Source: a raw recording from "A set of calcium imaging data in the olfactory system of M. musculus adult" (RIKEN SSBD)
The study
In vivo two-photon calcium imaging of the adult mouse olfactory system (sensory neuron cell bodies, their axon terminals in glomeruli, mitral/tufted cells), comparing activity during nasal airflow and during odors at several dilutions.

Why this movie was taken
It is one recording of many, not chosen for what it shows. A living, tracheotomized mouse has GCaMP3 (brighter when calcium rises) in mitral/tufted cells, inferred to be dendrites in glomeruli. Octylamine 1:100 (inferred from the file label) is given for 12 s; onset at about 55 s is inferred, not recorded. Artificial sniffing, about one cycle per 0.6 s, is also inferred. Both panels show the same 171 x 32 µm strip, 0.66 µm per pixel. Top: gray fluorescence, fixed contrast, lightly smoothed. Bottom: dF/F against the mean of 48-53 s, 4 µm blur: black no change, red +30%, yellow +80%, white +150% or more, blue -25%, cyan -50%. 270 frames, 0.103 s apart, each the mean of 3 scans, cover 48.0-75.8 s of an 81 s recording. No motion or bleaching correction; detector offset not subtracted. No structure is labelled.

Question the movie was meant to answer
Does mitral/tufted cell calcium signal change around the odor period or with sniff cycles, and if so where and when?

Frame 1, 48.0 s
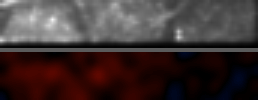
Mitral and tufted cells, the output neurons of the olfactory bulb, appear here probably as apical dendritic tufts packed into glomeruli. Each glomerulus is known to collect axons from sensory neurons sharing one odorant receptor. Their glutamate, amplified by external tufted cells and dendritic excitation within the tuft, depolarizes the dendrites and opens calcium channels and NMDA receptors, while periglomerular and short-axon cells restrain the response. GCaMP3 reports the calcium, smoothing spikes over several hundred milliseconds. The GCaMP3-bearing neuropil forms a bright, compact patch at one end, a moderately bright middle territory and a dim one at the far end, with darker seams that are probably glomerular borders filled with unlabelled juxtaglomerular cells. Resting brightness reflects sensor expression and focus as well as calcium, so it does not rank activity.

Octylamine should test which glomeruli are driven or suppressed, and artificial sniffing whether airflow alone paces them, since sensory neurons can also respond to airflow mechanically.

Before the inferred odor onset, the bright and middle territories sit modestly above their own baseline mean, by less than about 30%, while the dim one stays near zero. This fits ongoing, perhaps sniff-driven, dendritic activity shared by neighbouring territories, but a single frame cannot separate that from noise or tissue movement.

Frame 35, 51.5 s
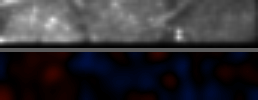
Before the inferred odor onset, the mitral/tufted dendrites already carry a small, regular rhythm. The bright and middle tufts rise and fall together by roughly 5% about every 0.6 s, with shared highs near 48.7 and 50.6 s, which strengthens the idea of activity shared between neighbours. The interval matches the inferred sniff cycle. In anesthetized mice, mitral and tufted cells lock to the breathing rhythm without odor, and airflow is thought to drive sensory neurons partly through mechanosensation (PMC7378796). The dim tuft barely takes part, so its sensory neurons may be less sensitive to airflow.

The bright tuft also sags about 10% below its mean from 49.6 to 50.3 s, while the middle one keeps swinging, slightly above its mean at 49.8 s and below it by 50.2 s. A local lull in glutamate-driven depolarization, with calcium cleared from the tuft, could cause this; a small local focus change remains possible. The swings come without measurable sideways tissue shift and the isolated bright spot does not follow them, so calcium is the likelier source, although no airflow trace is available.

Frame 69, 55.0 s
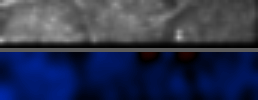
The mitral/tufted dendrites show no odor excitation by 55.0 s, only their airflow-like rhythm. The bright tuft pulses to about 9% at 52.2 s, 14% at 53.0 s, 11% at 53.6 s and 10% at 54.1 s, and the middle tuft rises with it to about 5-8% at 53.0, 53.5 and 54.1 s. Glutamate released with each airflow cycle could lift both together, with pumps clearing calcium between pulses. The dim tuft stays within about 4% until 54.6 s.

The pulses then weaken, and by 55.0 s all three territories lie below baseline, the bright one by about 11% and the others by about 6%. A drop in tonic glutamate drive could produce this within about half a second. Inhibition spreading between glomeruli through short-axon and periglomerular cells is another possibility.

The fall starts at or just before the inferred onset, so it cannot be called odor suppression; a trough in ongoing activity fits equally well. The isolated bright spot also dims briefly while the anatomy stays in place, so a small focus change remains possible. Persistence over the next seconds would favor real suppression.

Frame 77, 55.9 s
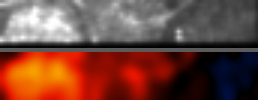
The bright territory's dendritic tufts now fire together, the first strong response in this recording. Their calcium signal returns to about baseline by 55.3 s and stays there through 55.5 s, then jumps to roughly 40% by 55.8 s and just over 50% across the tuft by 55.9 s. So fast a rise across the whole tuft fits a synchronized burst: sensory axons probably release glutamate, and external tufted cells and dendritic coupling recruit the mitral and tufted cells. Earlier airflow-like pulses never exceeded about 14% here, so this jump favors octylamine, although the onset time was itself inferred from such signals.

The middle territory rises less, to about 20% overall and 30% along a bright dendritic strand, while the dim one stays near or slightly below baseline. Weaker receptor input could explain the middle rise, though scattered light may contribute near the shared border. The steady isolated spot argues against a focus shift. The 55.0 s dip was transient, so it was not sustained odor suppression.

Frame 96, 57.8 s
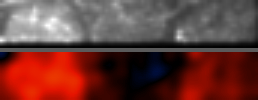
The bright territory's dendrites sustain their response as a train of sniff-rate pulses, which strengthens the case for octylamine drive over a single airflow burst. Their calcium signal stays raised throughout, peaking at 55.9 s (about 50%), 56.5 s (50%), 57.1 s (65%) and 57.7 s (40%), with troughs near 30% between, and passing 30-35% on its way down at 57.8 s. Peaks 0.6 s apart fit glutamate released with each sniff. Receptor adaptation, presynaptic inhibition or local GABA could explain the smaller last pulse.

The middle territory returns near baseline by 56.2 s and stays within about 8% of it even at the bright one's peak, so scattered light cannot explain its earlier rise except beside the border. Brief input curtailed by inhibition is plausible.

The dim territory stays slightly below baseline until about 57.3 s, then rises to roughly 15% by 57.8 s, about two seconds after the bright one. This may be late recruitment or release from inhibition. The tissue shows no matching sideways shift, and the isolated spot brightens only with the neuropil beside it, so local movement is a weaker explanation.

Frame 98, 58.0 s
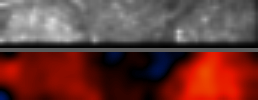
The third, dim glomerular territory now joins the response strongly, while the bright one sits in a trough of its sniff-rate pulsing. Calcium signal in the dim tuft climbs from roughly 15% to 33% in 0.2 s, rising through its neuropil and reaching about 40% around one small bright punctum. This supports my earlier idea of late recruitment. Its receptors may need longer exposure to octylamine, its glutamate input may build up over successive sniffs as reported for some mouse glomeruli (PMC8059884), or early inhibition may have lifted.

The bright tuft falls from about 32% to 16%, lower than its earlier troughs near 30%, as expected if glutamate drive is weaker and pumps clear calcium between pulses. Halving within 0.2 s is within reach of GCaMP3, whose calcium unbinding has a half-time near 0.13 s at body temperature (PMC4630588), so tissue movement need not be invoked. The middle territory stays near baseline, which argues against a field-wide brightness change. Whether the dim glomerulus inhibits the bright one cannot be told from this timing.

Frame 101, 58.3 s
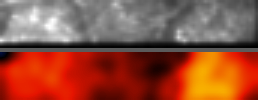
The bright glomerulus's dendrites fire their next pulse while the dim glomerulus's tuft keeps climbing, so both are now active together. Calcium signal in the bright tuft recovers from roughly 16% to 35% by 58.2-58.3 s, about 0.6 s after its 57.7 s peak, so lasting adaptation or inhibition by its neighbour is less likely. The dim tuft rises from about 33% to nearly 60% and fills most of its territory, no longer centred on one punctum.

The middle territory also lifts, to about 15%, leaving a seam beside the dim tuft near baseline. A fresh pulse of glutamate from sensory axons, perhaps carried by one sniff, could drive all three at once, with receptor affinity and local inhibition setting each size. The bright tuft has now peaked near 57.1, 57.7 and 58.3 s, which fits sniff pacing, though no airflow trace proves it. Its puncta brighten along with the surrounding neuropil, as a calcium rise would produce. The dim tuft's rise shows little pulsing yet, so successive inputs may be adding together.

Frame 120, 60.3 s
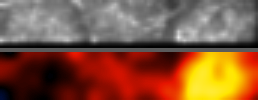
The dim glomerulus's mitral/tufted dendrites now carry the dominant response, while the bright glomerulus's dendrites pulse and then fall back toward baseline. Calcium signal in the dim tuft reaches about 80% by 58.6 s and peaks near 100% at 59.1 s, then pulses again to about 95% at 59.7 s and 85% at 60.2 s, with a dip to about 70% at 60.0 s. Glutamate pulses arriving before the previous calcium and GCaMP3 signal has cleared could sustain this plateau. A weaker patch within the tuft matches a darker gap in its neuropil.

The bright tuft peaks at about 40% at 58.9 s and 35% at 59.6 s, with troughs near 20%, then drops to about 5% by 60.3 s without a clear pulse near 60.2 s. Receptor adaptation or inhibition therefore regains plausibility after I had called it less likely. Its highs at 58.3, 58.9 and 59.6 s fit sniff pacing, and the tissue shows no matching sideways movement.

The middle territory rises slowly, to about 20% by the end, perhaps as its own drive builds.

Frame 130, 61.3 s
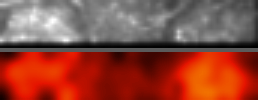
The dim glomerulus's response wanes while the inferred odor is still on, and the bright glomerulus's dendrites fire again, so the two become nearly equal. Calcium signal in the dim tuft steps down from about 80% to 55% by 60.6 s, recovers to 65% at 60.9 s, then falls to roughly 40-45%. Weaker glutamate release, through receptor adaptation or presynaptic inhibition, probably lets pumps outpace calcium entry. In anesthetized mice, long odor exposure reduces glomerular responses mainly through adaptation in the sensory neurons (PMC4585128).

The bright tuft makes a small rise to almost 20% near 60.6 s, returns close to baseline by 60.9 s, then climbs to nearly 35% by 61.3 s. It can still be driven, so its drop at 60.3 s was a pause rather than lasting adaptation or inhibition.

Its rises, roughly one inferred sniff apart, suit airflow pacing. The dim tuft tends to dip when the bright one rises, which could mean different response phases or mutual inhibition. Without matching tissue displacement, the exchange more likely reflects calcium than tilt. The middle territory stays near 15-25%.

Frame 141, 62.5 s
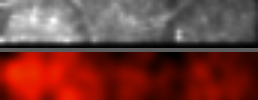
The dim glomerulus's mitral/tufted dendrites lose most of their response while odor is still presumed present, in pulses rather than a smooth decay. Their calcium signal peaks near 50% at 61.4 s, drops to about 20% by 61.9 s, rebounds only to roughly 35% at 62.1 s and ends near 15%. Shrinking pulses suggest weaker glutamate release each cycle, through receptor adaptation or presynaptic inhibition, with pumps clearing calcium between them.

The bright tuft keeps pulsing, high at 61.3, 61.9 and 62.5 s (about 30-40%) and near 15-20% between. Both tufts thus repeat every 0.6 s, the dim one about 0.2 s later, strengthening the case for sniff pacing with different response phases. The middle territory's small rises now fall in the bright tuft's troughs, whereas before odor the two rose together. Odor has therefore probably moved the middle tuft's firing to another part of the sniff cycle.

Mutual inhibition could also alternate the tufts. Tissue movement is a poorer explanation, because a fixed airflow-locked motion should not reverse one tuft's timing while leaving its neighbour's unchanged, and the dim tuft's fall is not too fast for GCaMP3.

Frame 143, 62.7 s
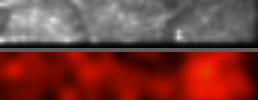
The dim glomerulus's mitral/tufted dendrites fire another, smaller pulse as the bright glomerulus's dendrites fall, repeating the alternation. Calcium signal in the dim tuft climbs from roughly 15% to 24% by 62.6 s and nearly 30% by 62.7 s, across most of its neuropil and strongest around its punctum. This comes about 0.6 s after its 62.1 s rebound to 35%, continuing the series of shrinking pulses: the tuft remains drivable, probably by glutamate released with each sniff, but each cycle drives it less. The bright tuft drops from about 30% to 16% over the same 0.2 s.

Different response latencies to one airflow cycle could produce this order, as could inhibition between glomeruli. The bright tuft's fall is within what calcium clearance and GCaMP3 unbinding can follow, and the tissue does not shift with it, so movement is not needed to explain the exchange. The middle territory dips to about 10%, then recovers to about 15% in the bright tuft's trough, as before.

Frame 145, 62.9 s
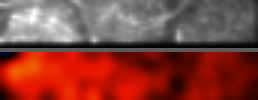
The bright glomerulus's dendrites fire again as the dim glomerulus's pulse subsides, reversing the alternation within about 0.2 s. Calcium signal in the bright tuft rises from roughly 16% to 22% by 62.8 s, then to about 35% by 62.9 s, with its strongest parts near 45% or more. This comes about half a sniff cycle after its trough, as expected if sensory axons release glutamate with each airflow pulse. The dim tuft falls from nearly 30% to 24%, then about 16%.

The middle territory climbs first, to roughly 23% at 62.8 s, and stays raised as the bright tuft fires. Its rises are therefore not confined to the bright tuft's troughs, which argues against strict inhibition between those two.

The dim tuft's loss is slow enough for calcium clearance and GCaMP3 unbinding to produce. Its punctum fades and the bright tuft's puncta brighten together with their surrounding neuropil, as expected when calcium falls in one tuft and rises in the other.

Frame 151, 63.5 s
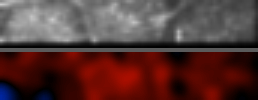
The bright glomerulus's dendrites finish their pulse and lose nearly all of their odor-period response, with no new burst by 63.5 s. Their calcium signal peaks near 35% across the tuft at 63.0 s, falls to about 22% by 63.2 s and 6% by 63.5 s, slightly below baseline at one edge. Glutamate release probably paused while pumps cleared calcium. A similar collapse at 60.3 s reversed, so this does not yet show lasting adaptation or inhibition.

The dim tuft makes only a small rise, to about 19% at 63.3 s. This comes roughly 0.6 s after its last pulse and 0.3 s after the bright peak, which fits sniff pacing with a later phase and weakening drive. The middle territory falls to about 10% by 63.1 s, then rises to almost 20% at 63.4 s in the bright tuft's trough, so the collapse is not field-wide dimming.

Three tufts peaking in turn within one cycle, with no tissue shift to match, fits glomerulus-specific timing of sensory drive better than movement.

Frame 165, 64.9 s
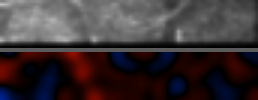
The bright and dim glomeruli's dendrites stay close to baseline for about two inferred sniff cycles, so the strong response has lapsed while octylamine is still presumed present. The bright tuft manages only about 10% at 64.2 s, slips to baseline or just below by 64.7 s and ends near zero. The dim tuft keeps tiny pulses, about 14% at 63.8 s and 9% at 64.4 s, each smaller than the last, before reaching baseline. This is longer than the pause at 60.3 s, so sustained loss of drive becomes more plausible: receptors may have adapted, or presynaptic inhibition may limit glutamate release, with pumps clearing the remaining calcium.

The middle territory still swings fully, to about 18-20% at 63.4, 64.0 and 64.6 s and near 5% at 63.7 and 64.3 s. Regular 0.6 s pulses fit airflow- or odor-driven input arriving with each sniff. Its highs fall in the bright tuft's troughs, the reverse of their shared timing before odor, and the isolated spot does not follow the rhythm; both argue for calcium over tissue movement.

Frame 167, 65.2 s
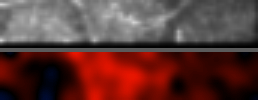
The middle glomerulus's mitral/tufted dendrites fire another sniff-rate pulse across nearly their whole territory while the bright glomerulus stays quiet. Calcium signal in the middle tuft rises from near baseline to roughly 11% by 65.1 s and 23% by 65.2 s, along its strand and through the surrounding neuropil. A synchronized burst driven by sensory glutamate could do this in about 0.3 s. With octylamine still presumed present, the drive may be late odor input, airflow, or relief from inhibition now that the neighbours have lapsed.

The rise comes about 0.6 s after the 64.6 s high and is slightly larger than it, so the middle tuft's pulses are not fading as its neighbours' did. The diffuse neuropil brightens along with the strand, the bright tuft shows no matching fall and the isolated spot stays sharp, all of which favor calcium entry over movement. The dim tuft lifts only slightly, by less than about 10%.

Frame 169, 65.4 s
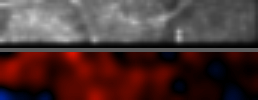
The middle glomerulus's mitral/tufted dendrites lose their rise almost as fast as they gained it, so the event at 65.2 s was a brief pulse rather than the start of a sustained late response. Their calcium signal slips from about 23% to 17% at 65.3 s, still strongest along the strand, then to about 10% across most of the neuropil by 65.4 s. A short glutamate pulse, perhaps curtailed by periglomerular inhibition, could end calcium entry, and GCaMP3 releases calcium fast enough at body temperature to halve within 0.2 s (PMC4630588).

The bright tuft's neuropil lifts from about 2% to 8% as the middle one falls, with one edge below baseline. This continues their half-cycle alternation, as if each sniff drives the two glomeruli at different phases. Inhibition between them is possible, but so small a bright rise gives it little support. The dim tuft returns to around baseline, showing no renewed odor drive.

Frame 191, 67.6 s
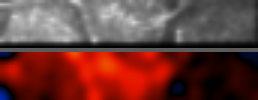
The middle glomerulus's mitral/tufted dendrites make their largest rise so far, just after the inferred end of octylamine at about 67 s. Until then they keep pulsing every 0.6 s, to about 18% at 65.8 s, 21% at 66.4 s and 16% at 67.0 s, returning to about 5% or less between. At 67.6 s they reach nearly 30% across the territory, a little more on the strand. This comes about 11.9 s after the bright tuft first fired, close to the 12 s exposure. An off-response, rebound from inhibition or a strong sniff-driven glutamate pulse could explain it, but one high point cannot separate them.

The bright tuft pulses in between, to about 18% at 66.1 s, 17% at 66.7 s and 25% at 67.3 s, so its loss of drive at 64.9 s was not complete. Each sniff therefore seems to drive the two tufts half a cycle apart. Tissue movement is a poor explanation, since the two rose together before odor and no displacement accompanies the swings. The bright tuft keeps about 14% at 67.6 s, and the dim tuft stays near baseline.

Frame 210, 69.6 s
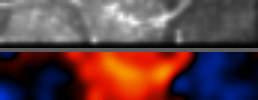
The middle glomerulus's mitral/tufted dendrites turn their rise into a sustained response, the strongest they have made, after octylamine has presumably ended. Their calcium signal climbs to about 35-40% across the tuft by 67.9 s, peaks at 68.7 s near 55%, with 70-75% along the strand, then eases to about 55-60% on the strand by 69.6 s. Lasting roughly three inferred sniff cycles, this is more than the single sniff-driven pulse I considered. A true off-response, rebound from inhibition, or lingering odor reaching its receptors could each maintain glutamate drive.

The bright tuft rises with it to nearly 30% at 67.9 s, falls to baseline by 68.8 s, gives one more pulse of about 17% at 69.1 s, then goes quiet. That shared rise makes simple tilt a poor explanation.

The dim tuft settles about 7-9% below baseline from 68.0 s, as the middle one climbs. Lateral inhibition or reduced resting drive could do this; so abrupt a step is unlike bleaching. The isolated spot also dims by several percent, so slight defocus may add.

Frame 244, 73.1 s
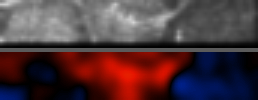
The middle glomerulus's mitral/tufted dendrites hold their post-odor response for more than a second, then let it fade in a staircase of sniff-rate pulses. Calcium signal along the strand peaks near 55% at 69.9, 70.5 and 71.2 s, then about 45% at 71.8 s, 35% at 72.4 s and 30% at 73.0 s, with troughs that sink from about 45% to 20%. The decline over two seconds is slower than GCaMP3 unbinding, so glutamate drive probably weakens gradually rather than stopping. Octylamine clearing slowly from the nose, or a waning off-response or rebound, could do this, while each sniff still delivers its own pulse.

The strand keeps its place and the isolated spot does not pulse, so calcium is likelier than movement for both the decline and the rhythm.

The bright tuft stays around or slightly below baseline. The dim tuft remains about 4-9% below even as the middle one declines, which weakens my suggestion of lateral inhibition and leaves reduced resting drive or slight defocus.

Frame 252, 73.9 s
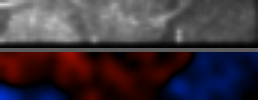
The middle glomerulus's mitral/tufted dendrites keep pulsing at the sniff rate on top of their fading post-odor response. Calcium signal along the strand falls from about 30% to 10% by 73.3-73.4 s, recovers to 25-30% by 73.6 s, then drops below 10% by 73.9 s. Glutamate released with each airflow cycle could lift the tuft. Removing two-thirds of the signal in 0.3 s requires quick calcium clearance, but GCaMP3 itself can follow it at body temperature (PMC4630588).

The bright tuft does the opposite on a small scale, averaging about 6% below baseline at 73.6 s and 5% above by 73.8-73.9 s. The two tufts thus stay half a cycle apart, although they rose together before odor, so a shift in response timing that outlasts the odor is likelier than airflow-locked movement, which should keep one fixed relation. The dim tuft stays about 7-10% below baseline and does not pulse, showing no renewed response.

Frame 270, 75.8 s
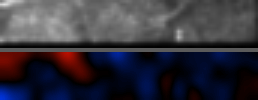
The middle glomerulus's mitral/tufted dendrites lose the last of their post-odor response in progressively smaller sniff-rate pulses. Calcium signal on the strand peaks near 20-25% at 74.2 s, then about 13% at 74.8 s and 9% at 75.4 s. The troughs sink too, from about 6% to slightly below baseline by 75.8 s. Because highs and lows fall together, glutamate drive is probably waning to its resting level.

The swings remain regular at about 0.6 s, with a small bright-tuft high near 75.0 s falling in the middle tuft's trough, so each airflow cycle probably still drives the two glomeruli at different phases. The bright tuft otherwise stays mixed around baseline, with a raised strip along its seam that may reflect slow displacement.

The dim tuft drifts from about 7% below baseline to 2-4% below, without pulsing. Bleaching would not reverse, so recovering resting drive or returning focus fits better.

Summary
In each glomerulus, sensory axons sharing one receptor type are known to release glutamate onto mitral/tufted dendrites, while periglomerular and short-axon cells restrain them. GCaMP3 reports the resulting calcium. Of three territories, probably separate glomeruli, the bright and middle ones pulsed together by roughly 5% every 0.6 s before odor; the dim one hardly did. The bright one fired first, jumping to about 50% at 55.9 s and peaking near 65% at 57.1 s, then pulsed until about 63 s. The dim one joined at 57.8-58.0 s, peaked near 100% at 59.1 s and declined through steadily smaller pulses to baseline by 64.9 s, while odor was still presumed present. Weakening glutamate release, through receptor adaptation or presynaptic inhibition, could explain these declines. The middle one responded weakly at first, then rose from about 67.6 s, peaked near 55% (70-75% on its strand) at 68.7 s and faded in pulses to around baseline by 75.8 s. Differing receptor input and local inhibition probably shaped these time courses.

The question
The movie answers yes for the odor period. Calcium signal changes differently in each territory: the bright tuft from 55.8 s, the dim tuft from 57.8 s and the middle tuft mainly after 67.5 s. Three repeat trials of this field show the same order, with the dim tuft about two seconds and the middle tuft about 12 seconds after the bright one. Attribution to octylamine is therefore likely but unproven, because onset is inferred and no blank is available.

Signals also follow an approximately 0.6 s rhythm, before and during odor, in all four trials. Sniff coupling is the likely cause. The swings come without measurable sideways tissue shift, are absent from the dim tuft when it is inactive, and fall no faster than GCaMP3's calcium unbinding broadly allows (PMC4630588). No airflow trace confirms it, and small focus movements cannot be excluded.

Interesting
First, the dim glomerulus starts about two seconds after the bright one yet responds more strongly. Lower receptor affinity, slower odor access, released inhibition or glutamate input that builds over sniffs, as seen in some mouse glomeruli (PMC8059884), could explain this. The order repeats, but its cause is open; sensory axon imaging and GABA receptor blockers across dilutions would test it.

Second, the middle glomerulus responds most strongly just after presumed odor end, 11.8-12.4 s after the bright tuft's onset in all four trials. That matches the 12 s exposure and makes a link to offset convincing. An off-response, rebound from inhibition or residual odor at falling concentration remain possible; varying odor duration while measuring odor at the nose would separate these.

Third, the bright tuft keeps its place in the rhythm throughout, the dim one follows about 0.2 s later, and the middle one shifts by about half a cycle between roughly 58.5 and 61.5 s and stays shifted. Fixed airflow-driven movement should not reverse one tuft alone, so odor has probably changed its timing within the sniff. Recording airflow, adding a calcium-insensitive red marker and changing sniff frequency would test it.

